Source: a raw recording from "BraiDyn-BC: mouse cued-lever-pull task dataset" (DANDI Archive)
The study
The collection links wide-field calcium imaging of the mouse dorsal cortex to behaviour while 25 mice learn over 15 sessions to pull a lever for water after a tone. The same mice were also imaged at rest and during sensory stimulation.

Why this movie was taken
It is one of many recordings, an awake resting-state session after training day 1, with the animal satiated. Head-fixed female VG1-GC#87 (VGluT1-Cre::Ai162, 92 days old) expresses GCaMP6s in excitatory neurons, imaged through the intact skull; the signal is population activity, not single cells. Olfactory bulbs top, visual cortex bottom, left hemisphere left. Left panel: blue-excited fluorescence, fixed contrast. Right panel: blue minus violet dF/F against each pixel's 25th percentile in this clip, -9.5% (black) to +39.8% (white); brighter = more active. Blood-flow signals are reduced, but some remain on vessels. The clip is a 0-59.4 s excerpt, 199 frames about 0.3 s apart, each averaging 9 raw frames, so faster events are blurred. Scale not recorded. No tones or rewards; no licks detected. Lever pulls: 11.2, 17.3, 42.8, 43.3, 44.5-44.9, 46.3, 49.5, 53.7 s. Load-sensor body movement (session average 1) is mostly 0.4-1.8 before 42 s, 4.3, 7.1 and 3.7 in the 2 s bins from 42 to 48 s, then 2.7 falling to 1.0.

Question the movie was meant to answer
How does activity across the dorsal cortex vary over time and place in an awake mouse without a task, and does it relate to its spontaneous movements?

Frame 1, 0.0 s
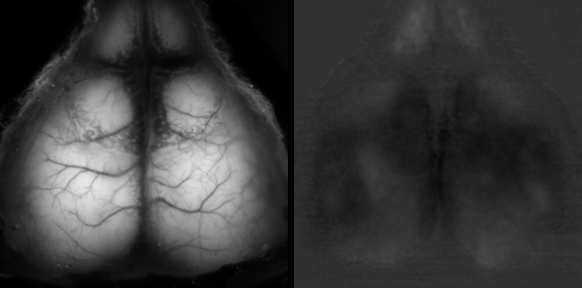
The dorsal cortex of this awake, head-fixed mouse is in a quiet, low-activity state. Through the intact skull we see both hemispheres, from the olfactory bulbs through frontal motor and somatosensory areas to retrosplenial cortex along the midline and visual cortex at the back. Excitatory neurons carry GCaMP6s, which brightens when spiking lets calcium in and dims over hundreds of milliseconds, so each patch sums the cell bodies and neuropil of many neurons. These areas are coupled through thalamus, callosum and long-range cortical axons. In other awake-mouse studies, neighbouring and mirror-image areas often fluctuate together, and movement and arousal recruit much of the cortex.

Here there is no cue or reward, so the recording asks how activity organises itself and whether spontaneous movement shifts it. At this moment, medial frontal and much of somatosensory cortex sit slightly below their own 25th percentile, while the olfactory bulbs, posterior visual cortex and a left parietal–somatosensory strip are modestly above it. The bulb signal could reflect sniffing-driven input, but breathing is not measured. The darkest midline band follows the sagittal sinus, so blood probably contributes there. No lever pull has yet occurred, which fits this quiet state.

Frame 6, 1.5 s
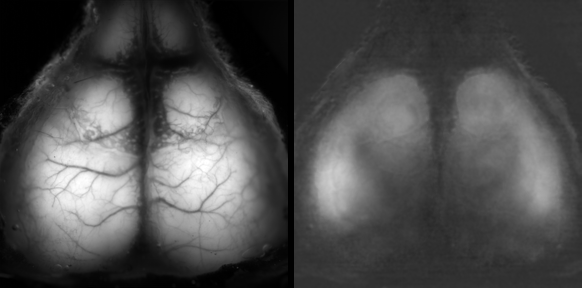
Excitatory populations in whisker-and-face somatosensory cortex and frontal motor cortex switch on together in both hemispheres, ending the quiet state within about a second. By 0.3 s, paired lateral patches, probably in or near barrel cortex, and weaker frontal patches have risen. By 0.6 s they form a continuous arc in each hemisphere, while medial parietal and retrosplenial cortex stays low. Activity then spreads more weakly inward, and at 1.5 s the lateral patches are brightest, the left especially.

Whisker sensory and motor areas are reciprocally connected, and callosal or shared thalamic drive could align the two sides. A bout of whisking or facial movement is a plausible trigger, but neither was measured; with no lever pull and low body load, an internally generated event is equally possible.

Posterior visual cortex instead dips at 0.9–1.2 s, then returns near baseline, perhaps through reduced firing, although residual blood signal could contribute. The olfactory bulb signal has faded, so it does not follow the cortical rise.

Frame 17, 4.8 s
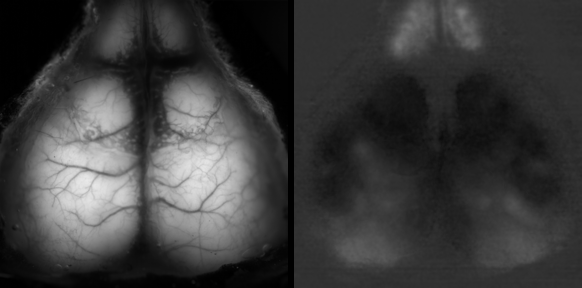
The first event sweeps through most of the dorsal cortex and then collapses, and a second, mainly posterior one follows. By 2.1 s excitatory activity has spread inward from the whisker-face and frontal areas to parietal and retrosplenial cortex. Posterior visual cortex joins last, rising steeply at 2.4 s while frontal cortex is still near its peak, so nearly all of the dorsal cortex is briefly active together. Corticocortical relays or staggered thalamic drive could give this order.

By 3.0 s most areas have dropped, leaving small paired lateral somatosensory foci. At 3.6–4.2 s parietal and visual populations rise again on both sides while frontal cortex, after dipping below baseline at 3.3 s, only hovers near baseline, so the posterior areas can activate separately. At 4.8 s that activity is waning, and frontal and lateral somatosensory cortex lie below baseline. Reduced firing after the shared burst is likely. Delayed blood inflow fits poorly, because the violet-excited blood reference is raised over frontal cortex, whereas added blood would darken it.

The olfactory bulbs brighten as the frontal signal falls, and stay bright through the posterior event, bringing back roughly the 0.0 s pattern. No lever pull accompanies this.

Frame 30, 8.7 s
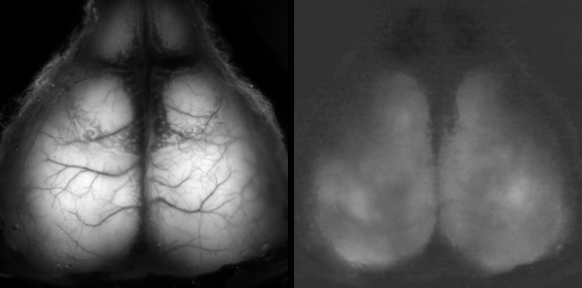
Excitatory cortex first falls into a deeper trough, then builds a second hemisphere-wide event. At 5.4 s frontal, somatosensory and retrosplenial signals reach the bottom of the range in both hemispheres. A widespread pause in firing is likely; blood inflow after the first event does not explain it, because the violet-excited reference is raised over these areas rather than darkened.

Frontal cortex recovers first, in two steps: an anterolateral frontal arc lights up at 5.7 s, fades at 6.0 s and returns by 6.3 s. At 6.6 s paired frontal motor and far-lateral somatosensory patches are active while the somatosensory strip between them remains low. By 7.5 s they form an arc around quieter parietal cortex, with visual cortex moderately active. At 7.8–8.1 s visual cortex drops back as the right hemisphere fills in ahead of the left, and by 8.4 s posterior areas lead while frontal cortex fades.

The last step repeats the earlier front-and-lateral to posterior order, which suggests a recurring route through shared circuits, though the right-sided lead argues against perfectly synchronous drive. The bulbs dim while cortex is still at its lowest, so the two do not simply alternate. Again there is no lever pull and body load is low; a fluctuation in arousal or unmeasured whisking could be the trigger.

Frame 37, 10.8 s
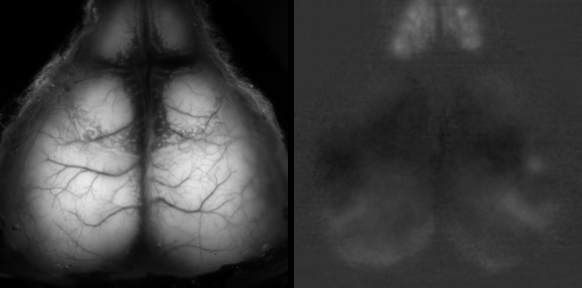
The second cortical event ends as the olfactory bulbs switch on. Frontolateral cortex fades first, through 9.3 s, while paired parietal–lateral somatosensory foci and visual cortex stay active. At 9.6 s frontal and lateral activity briefly refills, so the event does not decay smoothly from front to back. Excitatory activity then falls sharply from 10.2 s, and by 10.8 s medial frontal and somatosensory cortex are below baseline. Reduced firing is likely, since the violet-excited blood reference stays near its usual level.

Both bulbs brighten between 9.6 and 10.2 s, while cortex is still moderately active. Their patchy texture suggests clustered mitral/tufted-cell and glomerular activity rather than a uniform blood change; a sniff could drive it, but breathing is unmeasured.

A small right lateral somatosensory focus and a strip behind it outlast the collapse. The left counterpart of the focus is dark, suggesting local or one-sided input. A lever pull follows at 11.2 s, yet no broad motor-cortex rise precedes it here.

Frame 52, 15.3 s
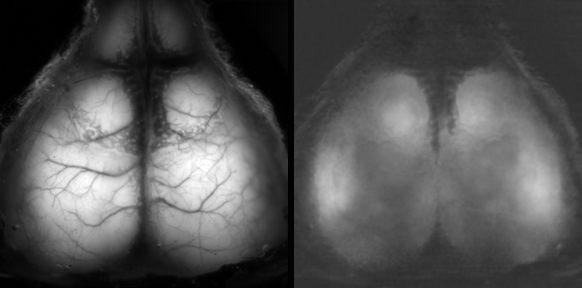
Excitatory cortex alternates between two bilateral networks, separated by near-global troughs. Frontal and somatosensory cortex are at their lowest at 11.1 s, just as the 11.2 s lever pull begins. By 11.4 s a frontolateral band, probably orofacial and forelimb sensorimotor cortex, has jumped to about 11% with weaker retrosplenial and visual activity, and by 11.7 s it has faded. The motor command within the 0.3 s blur, or limb feedback just after it, could drive this.

By 12.3 s medial and posterior cortex has plunged while the frontolateral band re-forms, strengthening through 13.2 s as lateral somatosensory and visual areas stay dark. No pull accompanies this, so the pattern is not specific to pulling. The violet-excited blood reference rises over the dark areas, so blood inflow is an unlikely cause; firing probably fell, though subtracting that reference deepens the trough.

By 13.8 s activity has switched to paired medial frontal and lateral somatosensory foci, probably whisker motor and barrel cortex. They fade at 14.4 s, then return stronger at 15.3 s with milder activity elsewhere. Reciprocal whisker-circuit connections could explain the pairing, and whisking the trigger, though it is unmeasured. The bulbs fade over 11.4–13.2 s without following these switches.

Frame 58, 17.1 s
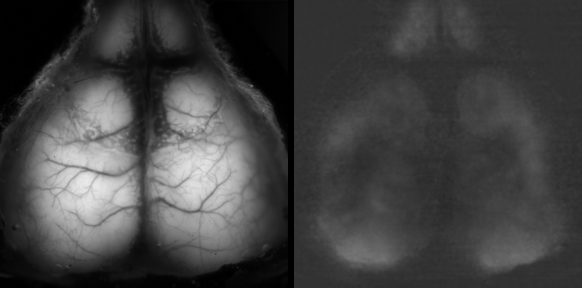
The whisker-circuit event holds for about a second, recruits posterior cortex, then shuts off almost everywhere. The paired medial frontal and lateral somatosensory populations, probably whisker motor and barrel cortex, stay strongly active through 16.2 s, which suggests sustained drive. Retrosplenial and parietal activity rises modestly and visual cortex strengthens last. By 16.5 s the frontal foci have dissolved into even, moderate activity, with posterior visual cortex now leading: the same front-and-lateral to posterior order as before.

Firing then probably drops abruptly across most areas, since the signal collapses within 0.6 s, about as fast as GCaMP6s can decay. At 17.1 s medial cortex is near or below baseline, sparing visual cortex and a faint frontolateral band. The bulbs, below baseline while cortex was active, switch on by 16.8 s as it falls, as they did around 4.8 and 10 s. A slow shared rhythm of arousal or breathing is one guess.

The 17.3 s pull is imminent, yet frontal motor activity is falling rather than building.

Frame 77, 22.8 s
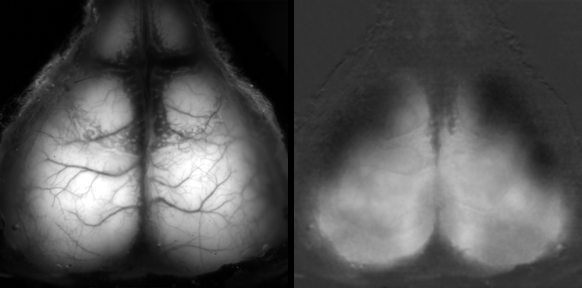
Excitatory cortex passes through its deepest trough of this stretch, then rebuilds from front to back into a strong posterior event. After the 17.3 s pull, medial somatosensory–parietal and visual populations are active at 18.0 s while frontal cortex falls below baseline. Limb feedback could contribute, but a similar posterior rise occurred near 4 s without a pull.

By 18.9 s the signal in frontal and somatosensory cortex reaches the display floor, probably from paused firing; the violet-excited reference is raised there, so blood inflow is not the cause. A frontolateral arc recovers first, from 19.2 s, with a left lateral somatosensory focus at 19.5 s. It becomes strong and reaches somatosensory cortex by 20.1 s, left ahead of right, dims at 20.7 s and returns. Visual cortex still lags at 21.9 s.

By 22.8 s parietal, retrosplenial and visual populations surge together, with a posterior visual patch weaker than its surroundings on the right, and frontolateral cortex drops, sparing a medial frontal strip. The raw fluorescence brightens too, supporting a calcium rise, though faint vessel traces remain. This fits coupled medial–posterior circuits, with no pull nearby.

The bulbs peak around 18.0 s and are quiet by 19.8 s, before the cortex has fully recovered.

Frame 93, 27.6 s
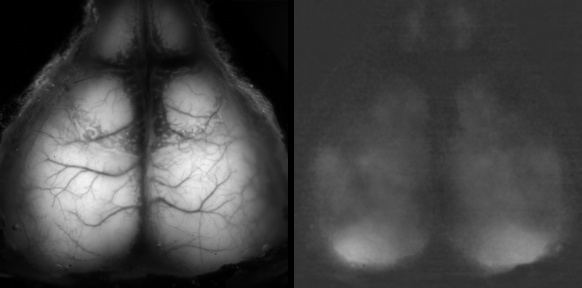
The posterior network surges twice before cortical activity subsides into primary visual cortex. At 23.4–23.7 s paired lateral parietal–somatosensory populations peak, right more broadly than left, and frontolateral cortex recovers. By 24.3 s retrosplenial, parietal and surrounding visual populations surge again, more strongly than at 22.8 s, while frontolateral cortex falls back a few percent below baseline. Such rapid opposing swings favour switching between neural networks, perhaps through shared thalamic or inhibitory control, over slow blood inflow alone. The skin outlines seen at both surges do not reveal facial movement, because skin and brain vessels shift together as one image.

From 25.2 s activity evens out across cortex, then fades, leaving bilateral posterior visual patches at 26.7–27.6 s, while frontolateral cortex dips below baseline once more at 27.3 s. These patches, probably V1, were less active than their surroundings during the surges, so V1 can separate from the rest of posterior cortex in either direction. Local recurrent or thalamic drive could sustain them. The bulbs brighten faintly, before the cortical decline, so cortical silence is not required.

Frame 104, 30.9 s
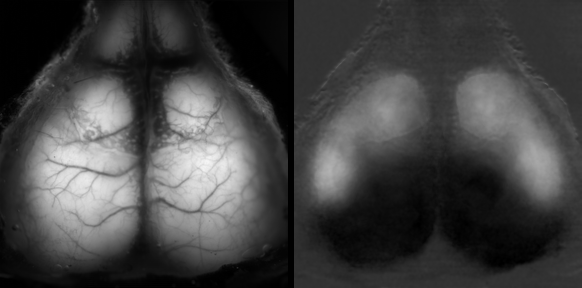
Excitatory activity flips from primary visual cortex to the frontal–whisker network, with posterior cortex driven to one of its lowest levels as the front switches on. A first switch is brief: at 27.9–28.5 s paired medial frontal and lateral somatosensory foci, probably whisker motor and barrel cortex, rise as V1 fades, then V1 returns by 28.8 s over even, moderate activity. Medial cortex falls below baseline by 29.1–29.4 s while V1 persists. The lateral foci reappear at 29.7 s, dim at 30.3 s, then merge with frontal motor cortex into strong bilateral arcs by 30.9 s.

Parietal and retrosplenial signals sink first; visual cortex plunges only between 30.3 and 30.9 s. That speed favours a pause in firing, perhaps through inhibition or lost thalamic drive, over blood inflow alone. The outlines along the fur and skin come from a small shift of the whole image, brain included, so they are no evidence of whisking. Whisking remains a plausible but unmeasured trigger, and there is no pull.

The bulbs peak around 28.8–29.4 s and fade before the arc forms, as they did around 18–20 s.

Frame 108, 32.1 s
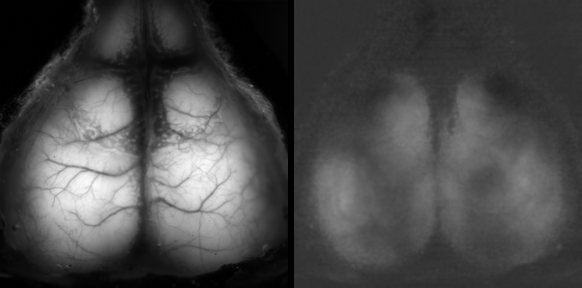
The frontal–whisker event gives way, through a brief widespread dip, to a second bilateral event that recruits medial and posterior cortex. At 31.2 s the frontolateral arcs are still strong while retrosplenial cortex begins to lift off the floor. By 31.5 s the arcs have faded to weak medial frontal and lateral somatosensory remnants, with parietal cortex dark and small visual patches emerging. A 0.3 s fall this large is fast for GCaMP6s decay, so reduced firing probably combines with imperfectly corrected blood or movement signal.

By 31.8 s paired frontal, lateral somatosensory and retrosplenial populations have rebounded together, consistent with shared thalamic or callosal drive. At 32.1 s anterolateral frontal cortex drops, most clearly on the right, as parietal and visual areas fill in, repeating the front-to-back handover. A medial somatosensory–parietal focus on the right fills in only about 1% less than its left counterpart, so the recovery is close to symmetrical. The bulbs stay quiet, and no lever pull accompanies the sequence.

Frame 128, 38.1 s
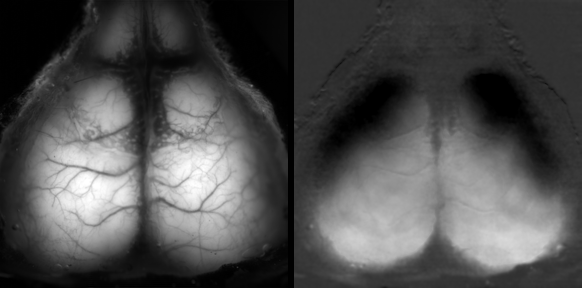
Excitatory activity drops across the cortex, then rebuilds into a strong posterior surge while frontolateral cortex goes silent. At 33.0 s frontolateral populations are at the display floor and most other areas are low, as the bulbs brighten faintly. Posterior cortex surges moderately at 34.2 s while frontolateral cortex stays below baseline. A frontolateral arc returns by 34.8–35.4 s around dim medial somatosensory–parietal foci, deeper on the right, and by 36.0 s activity is moderate nearly everywhere. A narrow right visual strip, bright from 35.1 s, may mark a retinotopic band or area border driven by local input.

At 36.3–36.6 s paired medial frontal and lateral somatosensory foci, probably whisker motor and barrel cortex, activate together just before the surge. By 37.2 s visual cortex leads, and at 38.1 s retrosplenial, parietal and medial somatosensory activity is high too. Here posterior visual cortex joins the surge, unlike at 22.8–24.3 s, so V1 is not consistently set apart. Shared thalamic drive with frontal inhibition is plausible. Vessel traces show some blood or image-shift contribution, but the opposite swings are also present in the raw fluorescence, body load stays low and there is no pull.

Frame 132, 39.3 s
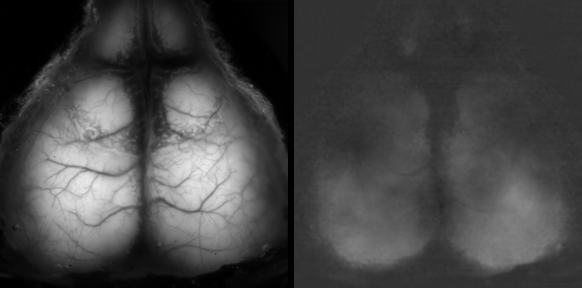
The posterior surge peaks and then ends as frontolateral cortex returns from silence, so the opposition between the two networks dissolves. At 38.4 s excitatory activity has spread from posterior visual cortex into lateral visual and parietal populations on both sides, while frontolateral cortex stays at the display floor. From 38.7 s the posterior signal fades and the frontolateral trough shrinks. The fastest step comes between 39.0 and 39.3 s, when both approach baseline together. Released inhibition or a shift in shared thalamic drive could explain this reciprocal return, with GCaMP6s decay setting part of its pace.

Modest activity outlasts the surge in visual cortex, strongest in a right lateral parietal–visual focus with a weaker left counterpart, probably reflecting local recurrent drive. A small spot in the left bulb also brightens.

The skin outlines fade along with the surge, but skin and brain shift together as one image, so they do not show a movement of the face. There is still no lever pull.

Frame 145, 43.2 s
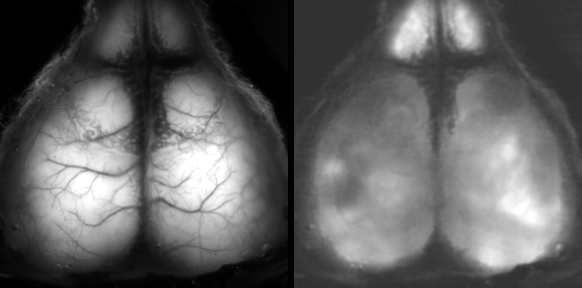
Excitatory cortex shifts from selective network activity to near-global activation as the mouse starts moving vigorously. The posterior activity drains away, leaving weak frontolateral arcs over a quiet cortex at 40.5 s. From 41.1 s parietal and visual populations rise again and the bulbs switch on strongly, perhaps through sniffing, well over a second before any pull. Body load averages a mildly raised 1.6 in this 2 s bin, so slight movement may already be under way.

By 42.0–42.3 s paired medial frontal and lateral somatosensory patches, probably whisker motor and barrel cortex, are low, deepest on the left, so this network can fall silent together as well as fire together. Suppression or lost thalamic drive is plausible. The frontal patches partly recover by 42.6 s, while the left lateral one stays deeply dark.

Nearly all cortex is rising at 42.9 s, with the 42.8 s pull, and is active at 43.2 s, most strongly right somatosensory–parietal cortex. Arousal input plus limb and body feedback could explain this; its speed and raw brightening favour calcium, though movement may contribute. The 2 s load bins cannot show which came first. The bulbs brighten further alongside cortex, whereas their earlier brightening came as frontal cortex fell.

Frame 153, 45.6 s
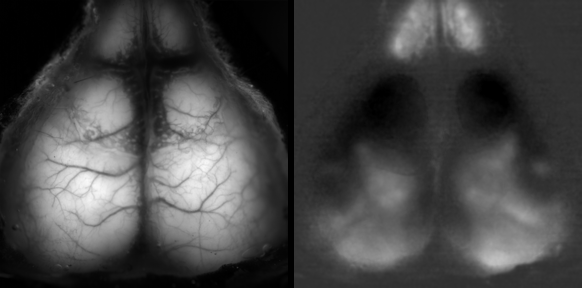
The near-global activation narrows to somatosensory-parietal and visual cortex, and frontal motor cortex drops out within the 2 s of highest body load (44-46 s bin). At 43.5 s excitatory activity is still climbing, most strongly in a right lateral parietal-somatosensory patch that stays intense through 44.4 s. By 44.1 s anterolateral frontal populations are already dimming. At 44.7 s, during the 44.5-44.9 s pulls, paired medial somatosensory patches, probably limb and trunk cortex, are among the most active. Limb and body feedback could sustain them, with the right lateral excess reflecting uneven input.

Frontal cortex then falls steeply to near the display floor by 45.6 s as posterior activity fades more slowly. The steepest fall follows the end of the pulls, and the load bin is too coarse to show whether the body was still moving. Reduced firing is plausible. Delayed blood inflow fits poorly, because uncorrected fluorescence only returns to about its baseline while the violet-excited reference rises, so the correction deepens the drop. A transient streak along the sagittal sinus at 44.7 s shows uncorrected blood or brain movement. The bulbs peak around 43.8-44.1 s and outlast the frontal activity, perhaps driven by sniffing.

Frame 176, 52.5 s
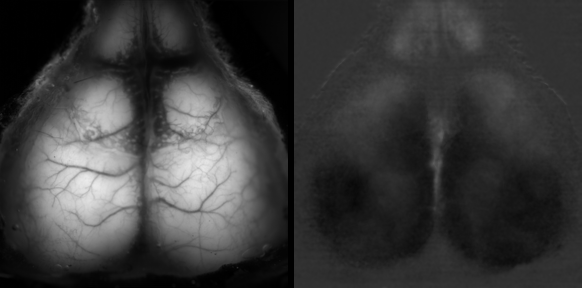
Cortex leaves its most vigorous movement state, passing from posterior activity through a deep trough to frontolateral activity and then into a second widespread trough. Frontal cortex climbs off the floor by 46.8 s, around the 46.3 s pull, while medial somatosensory-parietal and visual populations stay active through 48.0 s. Lateral somatosensory patches, probably barrel cortex, remain low between them, chiefly on the left, so activation is selective even with body load still raised. Limb and body feedback could sustain the medial patches.

By 48.6–48.9 s frontolateral and lateral somatosensory cortex are at or near the display floor, with only posterior visual patches and faint medial foci left, and the bulbs are falling as load eases, consistent with waning arousal or sniffing. A weak frontolateral arc appears at 49.2 s, before the 49.5 s pull, fades and returns more strongly by 50.1 s, extending into lateral somatosensory cortex at 51.3 s while visual cortex sinks. It resembles earlier pull-free arcs, so the pull need not be its cause. By 52.5 s it has weakened, and lateral and posterior cortex lie below baseline, probably from reduced firing.

The sagittal sinus streak returns and persists while neighbouring cortex swings, which suggests a slow post-movement change in blood or brain position rather than neuronal activity.

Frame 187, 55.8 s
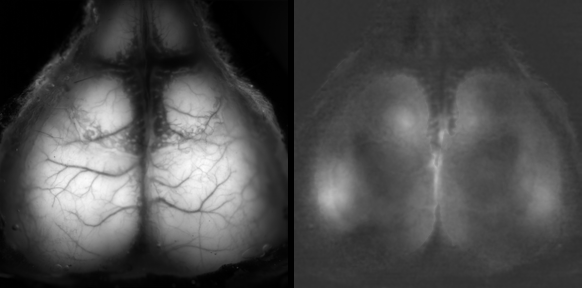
Excitatory cortex resumes the kind of switching seen before the vigorous movement, although body load is still about twice the session average: the whisker network fires twice, separated by a widespread trough. A bilateral frontolateral arc, probably orofacial and forelimb sensorimotor cortex, strengthens by 53.1 s, then hands over to paired medial frontal and lateral somatosensory foci, probably whisker motor and barrel cortex, at 53.7 s. The same order occurred at 13.2–13.8 s. The 53.7 s pull coincides, but the stronger second firing at 55.8 s has no pull, so whisking or internal drive is as likely a trigger.

At 54.0 s activity spreads into the somatosensory–parietal cortex between the foci, then fades; by 55.2 s most lateral and posterior cortex is near the display floor. Faint left barrel and medial frontal remnants survive, and the left-hemisphere foci are stronger at 55.5–55.8 s, perhaps reflecting residual local drive there. Retrosplenial cortex joins this second event, unlike at 30.9 s, so its coupling to the whisker network varies. The bulbs fade through both events.

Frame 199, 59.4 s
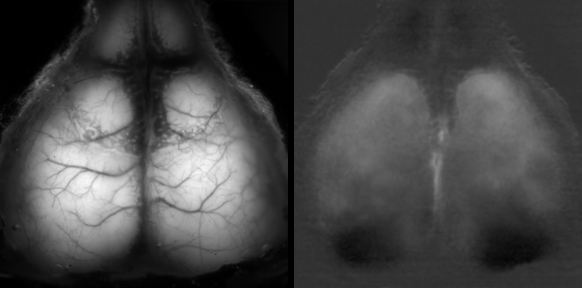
The front of the cortex stays engaged while posterior populations are repeatedly silenced, with no lever pull nearby. The whisker motor–barrel foci fade by 56.4 s and fire again at 57.0 s, with retrosplenial cortex again modestly active. By 57.6 s a broad frontolateral arc has replaced them, so the handover between these networks also runs opposite to the order at 53.1–53.7 s.

Visual cortex falls as the arc rises, nears the display floor at 57.9 s, partly recovers by 58.5–58.8 s, then drops again on both sides by 59.4 s. This speed favours paused firing, through inhibition or lost thalamic drive, over blood inflow alone. At 58.2 s paired round troughs remain in medial somatosensory cortex, probably limb and trunk areas active during movement; they fill within 0.3 s. Their symmetry suggests shared thalamic or callosal control.

The bulbs stay low. The clip thus ends with bilateral networks still switching as body load settles back to the session average: vigorous movement accompanied one near-global activation, but most switching occurred without pulls.

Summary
Excitatory neurons across the dorsal cortex act as bilateral networks, probably coordinated by corticocortical, callosal and thalamic connections; matching areas in the two hemispheres stay closely correlated throughout. From a quiet state at 0.0 s, whisker-face somatosensory and frontal cortex activated by 1.5 s, and activity reached visual cortex by 2.4 s. Similar front-and-lateral to posterior sequences recurred around 6–8.7, 15–17 and 19.2–22.8 s, separated by widespread troughs. The order was not fixed: posterior cortex also surged while frontolateral cortex fell (22.8–24.3 and 38.1 s), and the reverse held at 30.9 s. Swings within 0.3–0.6 s, also present in the raw fluorescence, suggest changes in firing. The violet-excited blood reference was raised over many of the troughs, so delayed blood inflow does not explain them, but subtracting it deepened some.

As vigorous movement began, posterior cortex and the bulbs rose from 41.1 s and nearly all cortex became active by 43.2 s. Activity then narrowed to somatosensory-parietal and visual areas, and frontal cortex neared the display floor at 45.6 s. As body load eased, frontolateral and whisker-network events returned (50–57.6 s), and visual cortex was low again at 59.4 s.

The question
The movie answers this partly. It clearly shows that resting activity varies over fractions of a second to seconds, in recurring and largely symmetrical patterns: near-quiet cortex (10.8 s), frontolateral activity over suppressed posterior cortex (30.9 s), and posterior surges (24.3, 38.1 s). Most switches had no lever pull nearby. Movement is linked to one distinctive state, the near-global activation at 43.2 s, which gave way to strong somatosensory-parietal and visual activity with low frontal activity. A second resting mouse from the collection shows the same picture during two bouts: strong medial somatosensory and visual activity, with anterolateral frontal cortex near baseline for most of both. Isolated pulls coincided with different patterns, and at 11.2 s the frontal rise appeared only after the pull began. Skin outlines around the head cannot stand in for facial movement, because skin and brain shift together as one image. One strong bout, 2 s load bins and unmeasured whisking, breathing and pupil size leave the cause, the timing and any hidden facial movements unresolved.

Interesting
1. The olfactory bulbs brightened as frontal cortex fell near 4.8, 10 and 17 s, usually while visual cortex was still active. They brightened far more with the whole cortex at 43.2 s, and across the clip followed body load closely, mostly because of that bout. Mitral/tufted cells lock to the sniff rhythm even without odour (PMC7378796), so sniffing that varies with arousal could drive this. I am fairly confident in the pattern, but not in the cause. Nasal airflow and pupil recording, then nostril occlusion, would test it.

2. Paired posterior visual patches, probably V1, separated from their surroundings in both directions: weaker than neighbouring cortex in the 24–25 s surge, active at 26.7–27.6 s and dark at 59.4 s, in the same place each time. V1 may receive its own thalamic or inhibitory control. I am confident in the patches, less in their identity. Retinotopic mapping, recording in darkness and simultaneous visual-thalamus recording would help.

3. At 43.2 s right somatosensory–parietal cortex was most active, while a left lateral somatosensory patch, dark since 42.0 s, remained relatively low. The task trains the right forelimb, whose contralateral cortex is on the left, so feedback from that limb alone would predict the opposite bias. Other limb or whisker input, posture, or local inhibition could explain it. I am confident in the asymmetry, but a single bout and possible movement artefact limit its meaning. Limb and whisker video over many bouts, with somatotopic mapping and a GFP control, would test it.

